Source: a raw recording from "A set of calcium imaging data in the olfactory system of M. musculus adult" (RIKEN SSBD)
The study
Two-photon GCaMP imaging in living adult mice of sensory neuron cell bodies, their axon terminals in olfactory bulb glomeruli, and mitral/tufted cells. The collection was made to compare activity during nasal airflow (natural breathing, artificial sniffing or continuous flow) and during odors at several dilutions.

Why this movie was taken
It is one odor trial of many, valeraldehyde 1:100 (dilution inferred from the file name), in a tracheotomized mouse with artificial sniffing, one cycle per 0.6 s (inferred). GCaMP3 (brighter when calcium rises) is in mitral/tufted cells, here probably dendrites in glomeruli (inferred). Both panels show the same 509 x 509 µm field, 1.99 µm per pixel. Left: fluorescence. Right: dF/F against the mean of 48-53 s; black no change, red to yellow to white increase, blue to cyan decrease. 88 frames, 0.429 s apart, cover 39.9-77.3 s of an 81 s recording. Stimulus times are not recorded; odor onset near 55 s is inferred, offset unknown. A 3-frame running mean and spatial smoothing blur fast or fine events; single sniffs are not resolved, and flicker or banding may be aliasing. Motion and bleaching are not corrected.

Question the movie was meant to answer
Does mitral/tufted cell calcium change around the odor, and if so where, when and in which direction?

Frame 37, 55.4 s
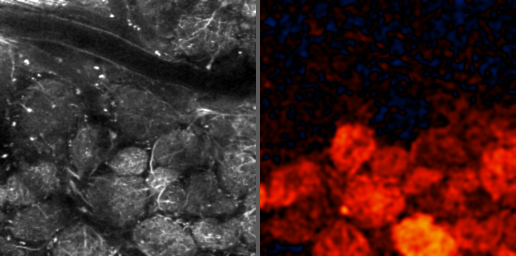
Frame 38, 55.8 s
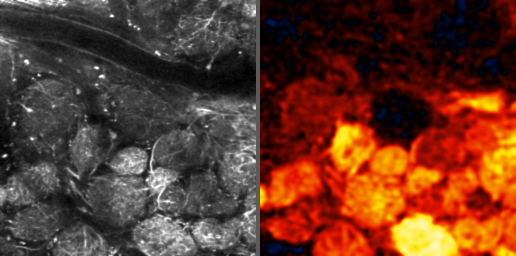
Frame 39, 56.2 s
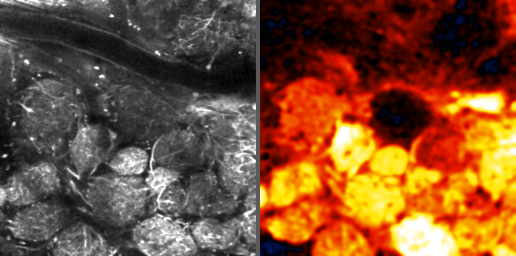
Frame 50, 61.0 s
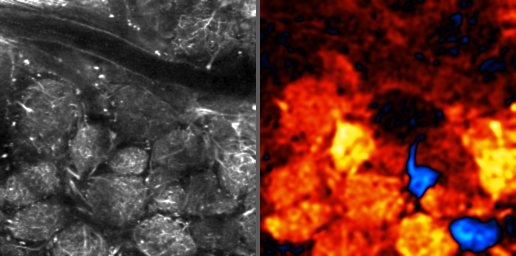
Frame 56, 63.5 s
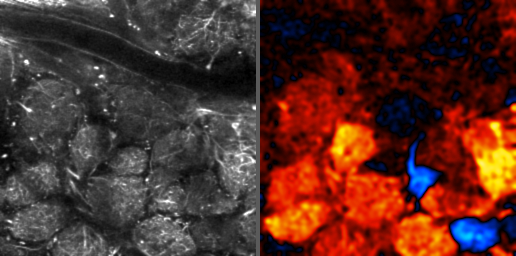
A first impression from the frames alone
Rapid reversal from excitation to deep, long-lasting suppression while neighbours stay active. Both units rise at odor onset, fall from about 56.6 s, cross reference within about three seconds of onset and stay low to the end, about 20 s, outlasting most excitation. Sharp borders against raised neighbours and dimming in raw fluorescence argue against motion. The two units are separated by active tissue yet reverse almost together. Inference: a shared inhibitory source or a common input property (possibly related receptors) could synchronise them; failed airflow drive is also possible.

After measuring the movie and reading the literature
Odor briefly excites, then suppresses, two glomeruli
In three of three repeats in one field of a mouse's smell centre, two small units brighten for about a second when the odor arrives, then drop to about half their resting level for the remaining 20 seconds and largely lose a rhythm that probably follows the sniff, while neighbouring units keep theirs during the odor.

What cannot be tested comes first: no blank, other odor, other animal or sensory-terminal recording was available. The cause, odor specificity and generality are therefore open.

Two units in one field, a curved dendrite with its tuft (A) and a lower-right glomerulus (B), do the same in 3 of 3 valeraldehyde trials. They rise within a second, peak at 56.2 s, cross rest at 57.1-57.7 s and settle 40-50% below it until the movie ends at 77.3 s. Reversal takes about 2 s, within the claimed 3 s. Drift is at most 0.3 pixel, no frames repeat, and a non-responding glomerulus loses only 8%. The three-frame averaging blurs timing to about a second but cannot make a 20 s drop. The observation stands.

A further measurement suggests what was lost. A 0.6 s sniff sampled every 0.429 s should appear at 0.66 Hz. A and B have that line before the odor. During suppression it falls 77-91% in A's tuft, 54-81% in its stem and 78-85% in B; after the inferred odor offset it is at or near background. It is not abolished during odor: the residue exceeds the strictest control in most trials. Of 17 rhythmic segments, which oversplit glomeruli, only those of A and B fall during odor; the other 15 keep at least 74%. By a strict cut in every trial only B passes, as A misses once. Field-wide airflow failure is therefore unlikely. That the line is the sniff is inferred, and a dim indicator may report a rhythm poorly.

Evidence against a simple story: glomerulus C and part of H also lose the rhythm after offset; D is strongly rhythmic but only briefly suppressed; and baseline rhythm does not predict late suppression across the field.

I put loss of excitatory drive, such as adaptation or depolarisation block of sensory neurons, at about 45%, and inhibition within the bulb at about 40%. Suppressed glomerular calcium is often paired with reduced glutamate (PMC8059884), but in anesthetised mice calcium suppression was the more frequent, and suppression survived GABA-B block and vanished with APV+NBQX (PMC8578712). The reader's single shared source is weak: B crosses first by 0.09-0.34 s, and the A-B correlation is unremarkable.

The likely source, Iwata and colleagues 2017, could not be read. The nearest paper opened, PMC8059884, already reports biphasic and suppressive glomerular responses, so this is a new case of a known kind. What remains is the long suppression with selective loss of the probable sniff rhythm, in two units of one field.

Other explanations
1. Inhibition of the M/T cells within the bulb (about 40%). For: begins about 1 s into field-wide excitation; PMC8578712. Against: persists about 10 s after most neighbours return to rest, but F and G stay raised, so a continuing source exists. Not excluded.
2. One shared inhibitory source or a common receptor property linking A and B (about 10% as a specific claim). B crosses 0.09-0.34 s earlier; A-B pre-odor noise correlation 0.38 is below A-D 0.64 and C-D 0.79. G also peaks in the same frame.
3. Field-wide airflow failure (<3%): 15 of 17 rhythmic segments keep the rhythm during odor.
4. Indicator nonlinearity: GCaMP may report the rhythm less well at low calcium, so part of the amplitude loss could follow from the low level rather than lost drive (not testable without spikes; plausible for part).
5. Motion, focus, bleaching, clipping or display (<2%).
6. The 0.66 Hz line is not the sniff (about 10%): sniff period is itself inferred. Its restriction to glomeruli and absence in vessel lumen and TR tree argue against scanner noise or pulsation.

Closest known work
Nearest opened: PMC8059884 (passages). Same: glomerular M/T tufts with excitatory, suppressive and biphasic responses (biphasic in 3.5% of glomerulus-odor pairs in glutamate). Differs: 2-4 s odors; no loss of sniff rhythm or >20 s persistence in the passages read. Left as new: the time course in A and B together with their selective loss of the probable sniff rhythm.
PMC8578712 (opened, passages): suppressed M/T GCaMP6f survives GABA-B block, lost with APV+NBQX. Differs: no long biphasic case in passages read.
PMC6597857 (opened, passages): artificial inhalation; suppression sparse and dependent on baseline activity. Differs: 0.25 Hz inhalation-triggered averages.
PMC11908152 (opened, passages): M/T glomeruli with falling responses at high dose. Differs: awake, dose series.
PMC7378796 (opened, passages): sniff-locked GCaMP signals in OSNs and M/T cells. Differs: not their loss during odor.
PMC7335155 (opened, passages): OSN antagonism; mentions inhibitory OSN responses. Differs: mixtures.
PMC3610170 (opened, passages): M/T odor dynamics; no matching case in passages read.
Not open: PMC6666444 (Lecoq 2009) and PMC6474342 (Economo 2016): leads only, and either could hold a closer case.

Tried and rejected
Measurements against my reading:
- Rhythm is not abolished during odor: residual above the strictest control in 2/3 (A tuft), 3/3 (stem), 3/3 (B) trials; stem in Valeraldehyde_4 falls only 54%. Subtracting an arbitrary 20% of the surrounding ring lowers it to 1.7-5.1, so neighbour light may contribute, but the fraction is a guess.
- A fails a strict 0.35 cut in 1/3 trials.
- After offset C (two segments in 3/3, a third in 2/3) and one H segment also lose it.
- Baseline rhythm does not predict late suppression across the field (Spearman -0.02, p=0.50); during odor the relation is positive, 0.35. D is strongly rhythmic and only briefly suppressed (down to -0.14 to -0.29 near 67.4 s).
- A-B noise correlation is not special. Phases across units not used.
- A and B start each trial bright and end dim, so they recover between trials at an unknown interval.
Averaging: the movie is a 3-frame running mean with spatial smoothing. It cannot make a 20 s drop to half, but it limits timing to about 1 s and cuts the 0.66 Hz line to 0.19 of its size; amplitudes were corrected for this, with controls corrected likewise. It did not create the line, since vessel and TR tree lack it. The odor window is only 8 s (about 19 frames); matched pre-odor windows give 30-78 for A and B.

